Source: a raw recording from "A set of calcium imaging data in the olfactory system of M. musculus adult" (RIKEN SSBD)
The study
The authors use in vivo two-photon GCaMP imaging at several levels of the adult mouse olfactory system, comparing activity during nasal airflow and during odors at several dilutions.

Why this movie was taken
It is one trial of a concentration series with ethyl hexanoate, amyl acetate and blank trials. A tracheotomized mouse receives artificial sniffing, one cycle per 0.6 s (inferred). Odor and dilution, ethyl hexanoate 1:300, are inferred from the file label. GCaMP3 (brighter when calcium rises) reports mitral/tufted cells of the olfactory bulb, inferred to be dendrites in glomeruli. Both panels show the same 509 x 24 µm strip, 0.66 µm per pixel. Top: fluorescence in gray. Bottom: dF/F against the mean of 48-53 s; black no change, red +30%, yellow +80%, white +150% or more, blue -25%, cyan -50%. There are 207 frames, 0.106 s apart, each the mean of 3 scans, covering 48.0-69.8 s of a 73 s recording. Odor onset, about 55 s (near frame 66), is inferred from other trials; offset is unknown. Panels are smoothed; detector offset, motion and bleaching are uncorrected. No breathing trace is supplied.

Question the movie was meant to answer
Does fluorescence along the strip change during the odor trial, and if so where, when, in which direction, and with any relation to the sniff cycle?

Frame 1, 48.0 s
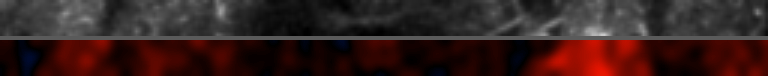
Mitral and tufted cells, the output neurons of the olfactory bulb, are filmed here probably through their dendritic tufts in glomeruli. Each tuft receives glutamate from olfactory sensory neurons that express one receptor type, so a glomerulus acts as one input channel, and local periglomerular and short-axon cells shape its response by inhibition. GCaMP3 reports the calcium that enters as the dendrites depolarize and fire, smoothed over a few hundred milliseconds. In other work, air movement alone locks sensory neurons and output cells to the sniff, at least partly because sensory neurons respond to mechanical force (PMC7378796). Artificial sniffing fixes that rhythm, so the trial can ask which channels ethyl hexanoate excites or suppresses, and whether it changes their coupling to airflow.

About seven seconds before the inferred odor onset, the bulb is already active and uneven. Mottled neuropil, probably several glomeruli, flanks a dim stretch crossed by thin processes, likely dendrites. One glomerulus-sized territory, about 80 µm wide, sits about 20% above its own pre-odor mean and nearly 30% at its brightest, while the far-end glomerulus is raised by roughly 10% and the rest is near baseline. Its cells are therefore probably at a high point of an ongoing fluctuation. Sniff-driven input is the leading guess, but spontaneous firing or tissue motion could also do this, and one frame cannot separate them.

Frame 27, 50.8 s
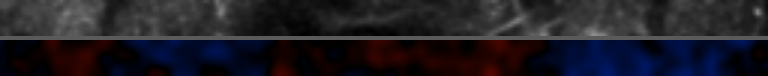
The bulb is already pulsing with the artificial sniff. Mitral/tufted calcium in every territory rises and falls by about 3-6% every 0.6 s, with peaks near 48.5, 49.1, 49.7, 50.3 and, across much of the strip, 50.9 s. Airflow acting on the sensory neurons is the likely drive, as in other work on odor-free sniffing (PMC7378796). The tissue shifts sideways by less than about 0.1 µm with each cycle, so lateral motion cannot produce the rhythm, although a small movement in depth could add to it.

The bright glomerulus also loses its raised calcium on a slower course. It falls from about 20% above its mean at 48.0 s to about 9% below by 49.0 s, too long a fall for one 0.6 s sniff cycle, so its tuft was probably coming off a brief extra bout of activity. It then averages about 5% low for a second, with its own weak sniff ripple, and it is near a trough again at 50.8 s. All of this precedes the inferred odor onset, so sniff-locked pulses plus slow swells are the background a real odor response must exceed.

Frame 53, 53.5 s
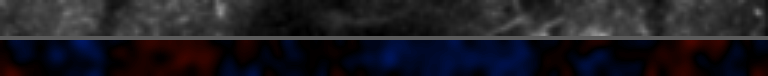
The same glomerulus goes through a second, weaker slow swell of mitral/tufted activity, still before the inferred odor onset, and the sniff rhythm rides on it. Its successive sniff peaks grow from about 6% at 51.1 s to 10% at 51.6 s and 12% at 52.1 s. Calcium is then back at baseline by 52.3 s and about 10% low at 53.1 s. Averaged over a whole sniff, the tuft goes from about 5% low to 5% high and back over roughly three seconds, so the swell is a slow change in excitability or drive and not a sniff phase.

The rest of the strip keeps a regular 0.6 s rise and fall, with no such swell. The territories do not peak together: the dim middle stretch leads, the far-end glomerulus and its neighbour follow, and this tuft peaks last, about 0.13 s after the middle stretch. One rigid movement of the tissue would make them all change at once, so channel-specific timing of airflow-driven input, or different cell types, fits better. By 53.5 s the tuft is near baseline, with no sustained activation.

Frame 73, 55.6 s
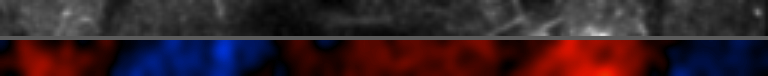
Just after the inferred odor onset, neighbouring glomeruli diverge, as an early ethyl hexanoate response would predict. Mitral/tufted tufts in the glomerulus beside the oblique dendrites go from baseline at 55.5 s to about 20% above within one frame at 55.6 s, with weaker rises of about 10% in the far-end glomerulus and the dim middle stretch. The territory next to the far-end glomerulus drops by about 9% and the tissue beyond the active glomerulus by about 5%, through inhibition or loss of their ongoing drive.

Before this, the whole strip keeps its 0.6 s sniff cycle, peaking at 53.9, 54.5 and 55.1 s and dipping between. The inner part of the far-end glomerulus reaches about 18% at 54.5 s. The neighbour falls after 55.1 s on schedule but then misses the rise that the other channels have already begun. A movement in depth would have to spare those channels, so it is a weak alternative, even though the thin bright process at the neighbour's edge dims most.

Opposite signs are hard to explain by shared airflow drive alone. Still, the tuft's rise only equals its level at 48.0 s, so persistence or repetition is needed to establish an odor response.

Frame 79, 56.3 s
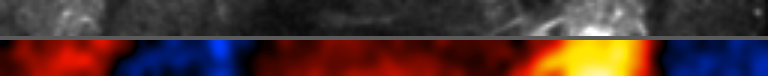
Mitral/tufted tufts in the glomerulus beside the oblique dendrites are now strongly excited, and ethyl hexanoate is the likely cause. Their calcium peaks at about 33% at 55.7 s, falls to 18% at 55.9 s, then jumps to 65% at 56.1 s and about 80% by 56.3 s, with the core above 100%, well beyond the pre-odor peaks. The adjoining dendrite brightens too while structures stay in place. Two more dilute ethyl hexanoate trials excite this same tuft, while a trial labelled blank does not, which supports an odor response.

The two steps are successive sniffs: they come 0.6 s apart and continue the pre-odor beat, the second adding to calcium not yet cleared. The far-end glomerulus follows, its inner part reaching about 24% at 56.3 s, and the middle stretch is raised by about 10%. The blank-labelled trial also raises these two, so their rise need not be due to ethyl hexanoate.

The far-end neighbour stays about 10% low and the thin process at its edge about 15-20% low. That neighbour and the tissue beyond the active tuft nearly lose their sniff pulses while the tuft beats strongly, so movement or focus is an unlikely cause. Lateral inhibition or loss of sensory drive fits. In other work, suppressed tufts usually also receive less glutamate (PMC8059884).

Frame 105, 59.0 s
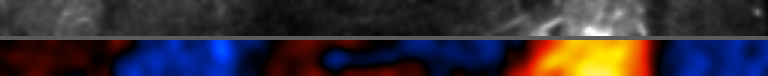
The mitral/tufted tuft beside the oblique dendrites is in sustained, sniff-locked excitation, as expected if ethyl hexanoate keeps driving its receptor channel. Its calcium rises and falls once per 0.6 s, with peaks of about 104, 116, 121 and 120% at 56.9, 57.4, 58.1 and 58.7 s. Its troughs climb from about 50% at 56.6 s to 73% at 59.0 s, so each sniff adds calcium to a plateau that does not clear, and the plateau is built within about three sniffs.

The tuft's timing changes as well. Before odor it peaked about 0.08 s after the far-end glomerulus; now it peaks about 0.03 s before it. Other work reports such an odor-evoked phase advance in mitral cells (PMC7378796), although the faster rise of a large signal could mimic part of it.

The far-end glomerulus keeps pulsing in its inner part, from about 3-9% in troughs to 10-16% at peaks, while its outer part sits at a steady 7% or so without rhythm. Its neighbour and the tissue beyond the active tuft hold about 12% low and almost lose the sniff rhythm, by more than four-fifths. A loss of both level and rhythm means suppressed drive; focus or detector drift would have left the pulses.

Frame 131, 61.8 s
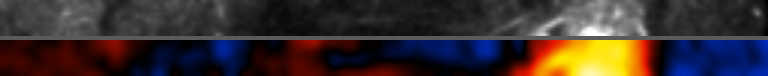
Ethyl hexanoate still drives the mitral/tufted tuft beside the oblique dendrites, more than six seconds after the inferred onset. Its calcium keeps one peak per 0.6 s sniff, at about 117, 112, 109 and 112% from 59.2 to 61.0 s, while the troughs ease from about 73% to 63-65%. The last peak, at 61.7 s, reaches only about 92%. Receptor or synaptic adaptation is therefore slight over ten sniffs, and the weaker final sniff may mean that odor delivery is starting to fall.

The inner part of the far-end glomerulus also follows each sniff, peaking at about 8-13% and returning near baseline between, so it is modulated but hardly excited on average.

Its neighbour slowly recovers from about 12% low to about 2% low at the 61.8 s peak, and its sniff pulses return with it, still less than half their pre-odor size. The suppression of this channel is thus fading while the odor still acts. The tissue beyond the active tuft stays about 12% low with almost no rhythm, so the two suppressed territories recover at different speeds.

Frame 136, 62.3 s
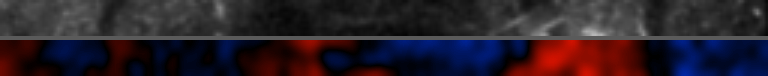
The excited mitral/tufted tuft loses most of its drive, probably because ethyl hexanoate delivery has ended or is ending. Its calcium falls without a rebound from about 80% above baseline at 61.8 s to 48% at 62.0 s and about 16% by 62.3 s, far below the 63-74% troughs of the plateau. The fall is fastest at first and then slows, with a time constant near 0.4 s, which fits calcium clearance and GCaMP3 decay with little new input. Nearby dendrites stay in place, so motion is an unlikely cause. The neighbour still takes its sniff, rising to about baseline at 62.3 s, while the tuft misses the peak due at the same moment, so an unusually deep sniff trough is already unlikely. A sudden rise in inhibition remains possible.

The side by the oblique dendrites stays highest, at about 20-25%. Suppression does not lift with the excitation: tissue beyond the tuft remains about 7-12% low, so slow inhibition or reduced input may persist there. The far-end glomerulus's neighbour dips to about 10% low at 62.0 s and returns near baseline at 62.3 s, which is its returning sniff rhythm.

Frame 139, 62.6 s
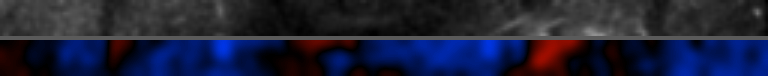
The mitral/tufted tuft has now shed its odor-evoked calcium, which strengthens the case that ethyl hexanoate drive has ended. About 0.8 s have passed since 61.8 s, more than one sniff cycle, without a rebound. Most of the tuft slides steadily from about 16% above baseline to zero by 62.6 s. Only a slanted patch beside the oblique dendrites stays about 15-20% up, having barely fallen. Those dendrites may have loaded more calcium, clear it more slowly, or still be receiving input; they could even belong to a different group of cells.

The rest of the strip dims over the same 0.3 s: the far-end glomerulus fades, its neighbour and the middle stretch sink to about 10% below baseline and the thin process to about 15%, and the tissue beyond the tuft is about 11% low. This is the falling phase of the regular 0.6 s cycle in the far-end glomerulus, its neighbour and the middle stretch, so airflow keeps pacing these channels. Because they also fell in every earlier cycle, a chance focus shift is not needed to explain the dip, though it may add slightly to the last part of the tuft's fall.

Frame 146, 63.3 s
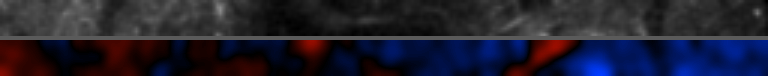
The mitral/tufted tuft driven by ethyl hexanoate now overshoots into a calcium low, so its excitation has ended and its output is probably suppressed. It slips from baseline at 62.6 s to about 6% below by 62.8 s and 11% below by 63.3 s, with one spot near 25% below, while its sniff pulses almost vanish. Both weaker ethyl hexanoate trials leave the same low and the same flat rhythm, and a trial labelled blank leaves neither. Bleaching or drift is therefore an unlikely cause. Post-odor inhibition, adapted sensory input or adapted output cells could each explain it; in other work, bulb responses often invert for seconds after odor (PMC13066794).

The slanted patch beside the oblique dendrites levels off near 15%, after losing its steep decline, so slow calcium clearance or lingering drive may hold it up.

The far-end glomerulus and its neighbour rise at 62.8-62.9 s, sink at 63.1-63.2 s and rise again from 63.3 s, on the 0.6 s sniff beat. The neighbour's mean and pulse size are back near pre-odor values, so its suppression has lifted. The middle stretch, mildly raised early in the odor, now runs about 5-10% low.

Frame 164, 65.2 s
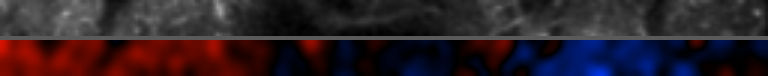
The bulb's channels now separate into sniff-modulated and silenced ones. Mitral/tufted tufts in the far-end glomerulus and its neighbour rise at 63.5, 64.1, 64.6 and 65.2 s and fall between, the same 0.6 s beat as before odor. The neighbour's peaks grow from about 9% to 12-14% above baseline, so its odor-time suppression has lifted and airflow probably drives it a little harder than before. The outer part of the far-end glomerulus steps up near 64.5 s: its peaks double from about 8% to 16-17% and its troughs stay raised.

The tuft that ethyl hexanoate excited remains about 10-15% low, with less than half of its pre-odor pulse. Lingering inhibition or adapted sensory or output cells would explain that; bleaching alone would not remove the rhythm. The slanted patch, steady near 15% until about 63.9 s, then fades smoothly to baseline by 65.2 s without sniff pulses, as expected if leftover calcium or drive in those dendrites finally runs out. Tissue beyond the tuft regains its rhythm slowly, its peaks climbing from near 10% low to about 1% low at 65.2 s.

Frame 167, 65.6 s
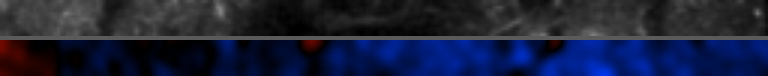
The sniff-modulated mitral/tufted tufts enter the falling phase of another cycle, while the tuft that ethyl hexanoate excited stays quiet. The far-end glomerulus and its neighbour hold about 8-16% above baseline through 65.4 s, then drop within roughly 0.2 s. By 65.6 s the neighbour and the inner far-end glomerulus are at or slightly below baseline, and only the outermost part of the far end remains raised. A trough about 0.4 s after the 65.2 s peak fits the 0.6 s cycle with a slower decay than rise.

A drop of this speed is within reach of GCaMP3 once airflow drive pauses, and it matches the falls seen in earlier cycles. The thin process falls by about 15%, and the dim middle stretch sinks to about 11% low, so a small sniff-linked movement in depth could still add to it.

The formerly excited tuft stays about 10-14% low at both peak and trough, moving far less than its surroundings, which supports lingering inhibition or adapted input. Tissue beyond it sinks again to roughly 9% low, so its near-baseline level at 65.2 s was a sniff peak.

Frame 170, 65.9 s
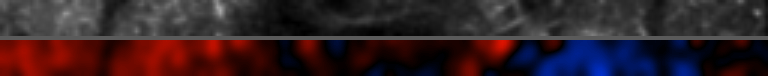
The sniff-modulated mitral/tufted tufts begin another cycle, most likely as the next airflow pulse drives their sensory neurons. The far-end glomerulus and its neighbour stay in their trough through 65.7 s, rise abruptly at 65.8 s and reach roughly 12-17% above baseline by 65.9 s. This is about 0.6 s after the last peak, so the rhythm continues.

The tissue around the oblique dendrites on the side of the middle stretch also jumps, from about 10% low to about 20% above at its top, with the middle stretch rising more weakly in step. This tissue belongs with the airflow-paced channels and never joined the strong odor response. The slanted patch that had kept calcium after the odor lies closer to the excited tuft; it stays near baseline and does not take part, so its slow fade remains compatible with leftover calcium.

The tuft that ethyl hexanoate excited stays about 11% low and barely follows, although tissue on both sides rises, with the part beyond it reaching baseline. Such local silence favours lingering inhibition or adapted input over strip-wide drift.

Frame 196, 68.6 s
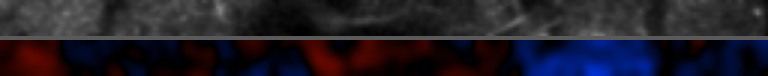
Airflow most likely keeps driving the mitral/tufted tufts at the far end and its neighbour. Their calcium peaks once per 0.6 s sniff, at 66.4, 67.0, 67.7 and 68.2 s, before falling again by 68.6 s. The neighbour reaches about 14-19% and the outer far-end glomerulus about 16-21%, with the strongest pulses at 67.7-68.2 s. These pulses are slightly larger than before odor, so these channels are at least fully recovered.

The dim middle stretch, which was below baseline after the odor, climbs back: its sniff peaks grow from about 7% to 12-13% and its average returns above baseline. The tissue around the oblique dendrites on its side swings in step, to about 20%, as does the thin process. A small sniff-linked movement in depth may contribute to so broad a swing.

The tuft that ethyl hexanoate excited stays about 11% low on average, with only about half its pre-odor pulse, six seconds after its excitation collapsed. Tissue beyond it recovers over the same time, from peaks at baseline to about 7% above. This favours lasting local inhibition or adapted input in the odor-driven channel.

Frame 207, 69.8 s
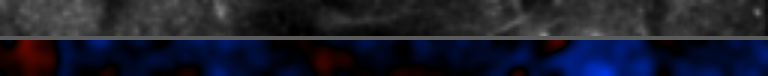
The channels still split as they did after odor: most mitral/tufted tufts follow the artificial sniff, while the one ethyl hexanoate excited remains low. The outer far-end glomerulus peaks at about 17-19% above baseline at 68.8 and 69.4 s, and its neighbour at about 11%, with troughs at 68.6, 69.2 and 69.8 s. The outer part stays about 6-8% raised even in troughs, perhaps because calcium does not fully clear between sniffs.

The neighbour, the dim middle stretch, the tissue around the oblique dendrites and the thin process keep the same beat. Because odor had removed the pulses from the neighbour and the tissue beyond the tuft while other channels kept beating, the rhythm is mostly airflow-driven activity, with a small movement in depth as a possible addition.

The formerly excited tuft averages about 10% low, and its core about 20%, nearly eight seconds after its collapse, and only its edges reach baseline. Since weaker ethyl hexanoate trials end in the same state and a trial labelled blank does not, lasting inhibition or adaptation is more likely than drift. Its pre-odor pulse has not returned before the movie ends, so the recovery time cannot be judged.

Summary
Mitral/tufted dendrites collect sensory-neuron glutamate in glomeruli, each tuned by one receptor type, while local interneurons inhibit them; GCaMP3 reports the resulting calcium. Before odor, every territory pulsed by about 3-7% with each 0.6 s sniff, probably through airflow drive. The glomerulus beside the oblique dendrites also showed slow swells, to 20% at 48.0 s and 12% at 52.1 s. From 55.6 s, soon after the inferred ethyl hexanoate onset, its calcium climbed sniff by sniff to about 80% at 56.3 s. It then swung every 0.6 s between roughly 65-75% and 105-120%, easing only slightly. Meanwhile the far-end glomerulus's neighbour and the tissue beyond the tuft fell about 12% below baseline and nearly lost their sniff pulses. Excitation collapsed from 61.8 to 62.6 s, probably because odor ended, and the tuft then stayed about 11% low with less than half its rhythm. The neighbour's rhythm began to return during the odor and was fully back by about 63.5 s; the tissue beyond the tuft recovered only by about 67.5 s.

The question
Yes, fluorescence changes, by place and sign. One glomerulus rises strongly from 55.6 to 61.8 s, falls by 62.6 s and stays low through 69.8 s. The far-end neighbour and the tissue beyond the tuft decrease from 55.5 s. The far-end glomerulus and the middle stretch rise weakly at first, to about 24% and 12%. A 0.6 s rhythm runs through the whole movie. During odor it grows about five-fold in the excited tuft, persists in the inner far-end glomerulus and nearly disappears in the suppressed territories. Without a breathing trace, absolute sniff phase is unknown, but relative timing is not: the tuft peaks about 0.09 s after the far-end glomerulus before odor and about 0.02 s before it during odor. Lateral movement is too small to cause the rhythm, and selective rhythm loss argues against movement in depth as its main source. Dilutions of 1:2700 and 1:8100 excite the same tuft about as strongly, while the trial labelled blank does not, so an ethyl hexanoate response is well supported. That blank-labelled trial does raise the far-end glomerulus and middle stretch for about six seconds, and mildly lowers the tissue beyond the tuft, so those changes are not odor-specific, or that trial is not a true blank.

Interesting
1. The excited tuft stays low and nearly loses its rhythm after odor, while its surroundings keep pulsing. This repeats in both weaker ethyl hexanoate trials and is absent in the blank-labelled one, so drift is unlikely. It could mean lasting inhibition, or adapted sensory or output cells; inverted post-odor responses are known in the mouse bulb (PMC13066794). Confident in the local low, less in its cause. Test: record longer, image sensory terminals, and block GABA receptors.

2. Suppression removes the sniff rhythm as well as the mean. In the far-end neighbour the pulse falls to about a quarter of normal here, half at 1:2700 and two thirds at 1:8100, while the excited tuft responds about equally at all three. Surround suppression may therefore still grade with concentration after the driven channel has saturated. Moderate confidence, with one trial per dilution. Other work finds that suppressed tufts usually receive less glutamate (PMC8059884), so loss of input must be separated from inhibition. Test: image glutamate and calcium together over repeated dilutions.

3. Odor advances the tuft's sniff phase by about 0.1 s relative to the far-end glomerulus, in all three ethyl hexanoate trials and not in the blank-labelled one. This resembles the odor-evoked phase advance reported for mitral cells (PMC7378796). Moderate confidence, because indicator kinetics or a changed waveform could shift the apparent peak. Test: record airflow and voltage or spikes in identified mitral and tufted cells.

